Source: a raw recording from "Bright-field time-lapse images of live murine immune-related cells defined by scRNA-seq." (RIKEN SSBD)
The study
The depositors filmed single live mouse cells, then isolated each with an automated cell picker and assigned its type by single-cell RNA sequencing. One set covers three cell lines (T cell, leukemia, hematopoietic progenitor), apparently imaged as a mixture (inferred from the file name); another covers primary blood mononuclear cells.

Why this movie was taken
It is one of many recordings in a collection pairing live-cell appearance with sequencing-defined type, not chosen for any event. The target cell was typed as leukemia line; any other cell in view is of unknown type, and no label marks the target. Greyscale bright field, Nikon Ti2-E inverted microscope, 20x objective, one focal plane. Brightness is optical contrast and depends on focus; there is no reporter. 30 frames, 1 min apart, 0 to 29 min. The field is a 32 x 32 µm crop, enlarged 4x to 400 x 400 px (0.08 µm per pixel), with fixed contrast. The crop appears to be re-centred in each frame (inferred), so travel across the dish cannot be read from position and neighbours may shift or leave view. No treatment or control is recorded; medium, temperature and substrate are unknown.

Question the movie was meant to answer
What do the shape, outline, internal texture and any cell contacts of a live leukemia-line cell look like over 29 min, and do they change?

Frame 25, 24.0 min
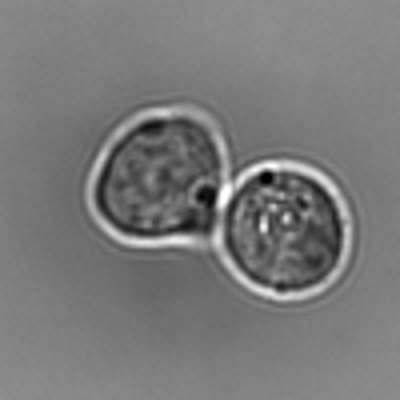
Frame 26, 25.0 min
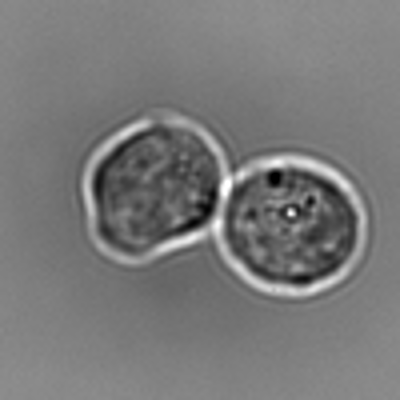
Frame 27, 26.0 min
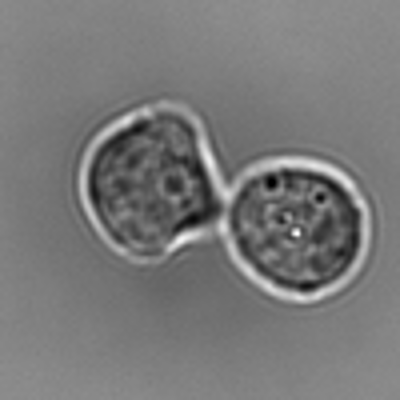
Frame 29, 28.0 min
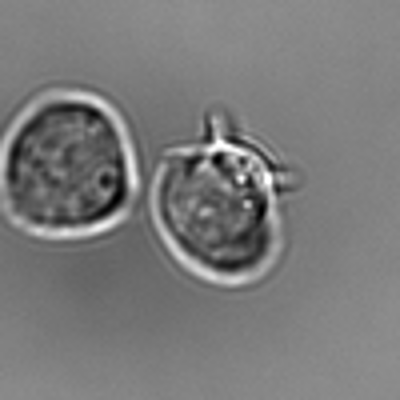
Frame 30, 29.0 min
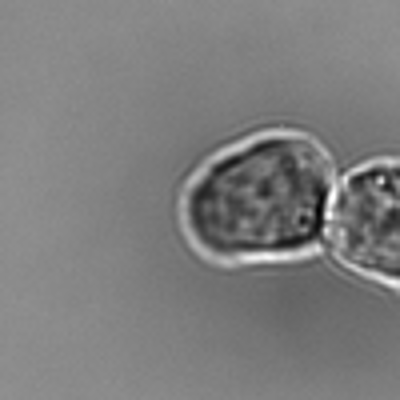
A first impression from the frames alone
Paired stubs and a refracting arc appear within one minute, where the halo had been smooth. At 27 min the granular cell has a smooth oval outline. At 28 min two stubs about 2 µm long stand almost perpendicular to the surface and flank a dark double arc. The usual bright rim is altered there, and the neighbouring margin is straight. An arc running between two stubs could be a thin veil or collapsed bleb held up by two actin-rich ribs seen edge-on, which would make it one structure and not two protrusions. This is inference. The notes report similar stubs in other leukemia-line recordings, so this may be a recurrent, undescribed protrusion type.

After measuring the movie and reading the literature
Leukemia-set cell raises a two-ribbed membrane ruffle
Within one minute a round mouse cell, smooth for 27 minutes, put out two short ribs with a curved edge between them, most likely an ordinary membrane ruffle of a kind already described in other cells.

Two round cells sit in contact for most of this recording. Over the last ten minutes the less granular partner becomes irregular, and at 28 min a gap is visible between them. In that frame the granular cell, smooth and oval a minute before, carries two short stubs with a curved double line between them. This is one event in one frame. At 29 min the crop cuts off that side, so its fate is unknown. No label marks the typed target, so this cell's leukemia identity is inferred.

One stub is about 2.2 µm long, the other 1.3-2 µm, with bases about 5 µm apart. A dark line lies outside the bright rim between them, and it is present in the native pixels, so enlargement did not create it. Such reversed contrast covers 21-32% of the granular cell's outline against 0-3% in eight earlier frames, over six settings; at the loosest contrast limit the difference disappears. The stubs lie near the image axes and the crop jumps at this frame, so a joining fault was tested. The test finds no seam, and it does detect an added step of one grey level and a deliberate splice. Both cells moved together, so the jump belongs to the crop.

The best comparison is plate4_77. Its cell has a smooth end at 9 min, two ribs with a faint arc joining them at 10 min, a cup-like fold at 11 min and a single small stub at 12 min. The exact form in the main movie, with the arc between the stub bases, was not seen in any of five other movies. Looser stubs or ruffles occur in three of three other leukemia movies and, by unblinded eye, not in one progenitor and one T cell. One cell per type cannot show enrichment. An automatic count was unreliable.

The best reading is a membrane ruffle: a thin sheet stiffened by ribs, partly out of the focal plane. What is seen is shape and contrast. That the arc is membrane, that the ribs contain actin, and that all three parts form one sheet are untested. Separate filopodia, a bleb or debris remain possible.

Such a structure would not be undescribed. Ruffles with spikes and veils forming within a minute, and tent-pole ruffles with two ribs holding a veil, are reviewed in PMC11507850; PMC8375126 says the latter also occur in cancer cells. The record does not mention the event, and no source paper was found. The observation stands; the claim of a new protrusion type is not supported. Fast membrane and actin imaging in depth would decide whether the arc is a sheet.

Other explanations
1) Two independent short filopodia or retraction fibres plus a defocused rim (about 12%). For: plate11_33 shows single projections (frames 7, 24-25), and the arc joins the stub bases, not tips. Against: all three appear together in one sector.
2) Bleb, collapsing or refilling (about 5%). For: rounded cell, curved second outline, straight neighbouring margin. Against: does not explain two straight stubs.
3) Debris or another object on the cell (about 5%). For: sudden, one frame. Against: stubs continue with the rim and resemble projections in other leukemia movies; no such object in earlier frames.
4) Stitching, double exposure or crop fault (about 2%). For: stubs lie near the image axes and the crop jumps at that frame. Against: 10 and 6 degrees off axis, no seam with a test that detects 1 grey level and a splice, sharp neighbour. A double exposure limited to this spot was not tested directly.
5) Whole-cell focus change (about 1%). Against: lower-left rim and neighbour keep normal contrast; a whole-cell change looks like plate4_77 frame 18, 99% reversed.

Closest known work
Nearest: PMC11507850 (opened, passages read), review. Linear ruffles have columnar spikes and veils and form within 1 min; tent-pole ruffles are two filamentous extensions holding up a veil, described in LPS-activated RAW264.7 macrophages. Same: two ribs, veil-like edge, rapid onset. Different: labelled 3D work on macrophages; here unlabelled, one plane, a cell in a leukemia-line movie, one frame, no macropinosome seen. What is left as new: only the setting, one bright-field example in this dataset.
PMC8375126 (opened, passages read): tent-pole ruffles, wave-like ruffles and filopodia as a continuum; says tent-pole ruffles also occur in other cells such as cancer cells.
PMC8355319 (opened, passages read): macropinosomes in macrophages, most from ruffle collision; contests the tent-pole twisting route.
PMC8042924 and PMC13406137 (not opened, abstracts only): Rac1-triggered lamellar ruffles; neutrophil macropinocytosis with ruffling.
The original tent-pole report was not retrieved and is known here only through these papers.

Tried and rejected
Automatic thin-protrusion count: frames flagged were 2 (this movie), 15, 20 and 11 in the leukemia movies, 6 in progenitor, 2 in T cell. Not used: it missed a stub in the main movie, and the flagged progenitor frames show notches and lumps on viewing. Reversed rim as a cell-type marker: rejected, the progenitor cell scores 17-84% from its own focus. Reversed rim at contrast limit 20: does not separate frame 29 from earlier frames. Seam test: negative, with positive controls passed; an added step of 0.5 grey level is only borderline. Recent daughters: cell areas are 108-126 µm² through frame 28, compatible but no proof.

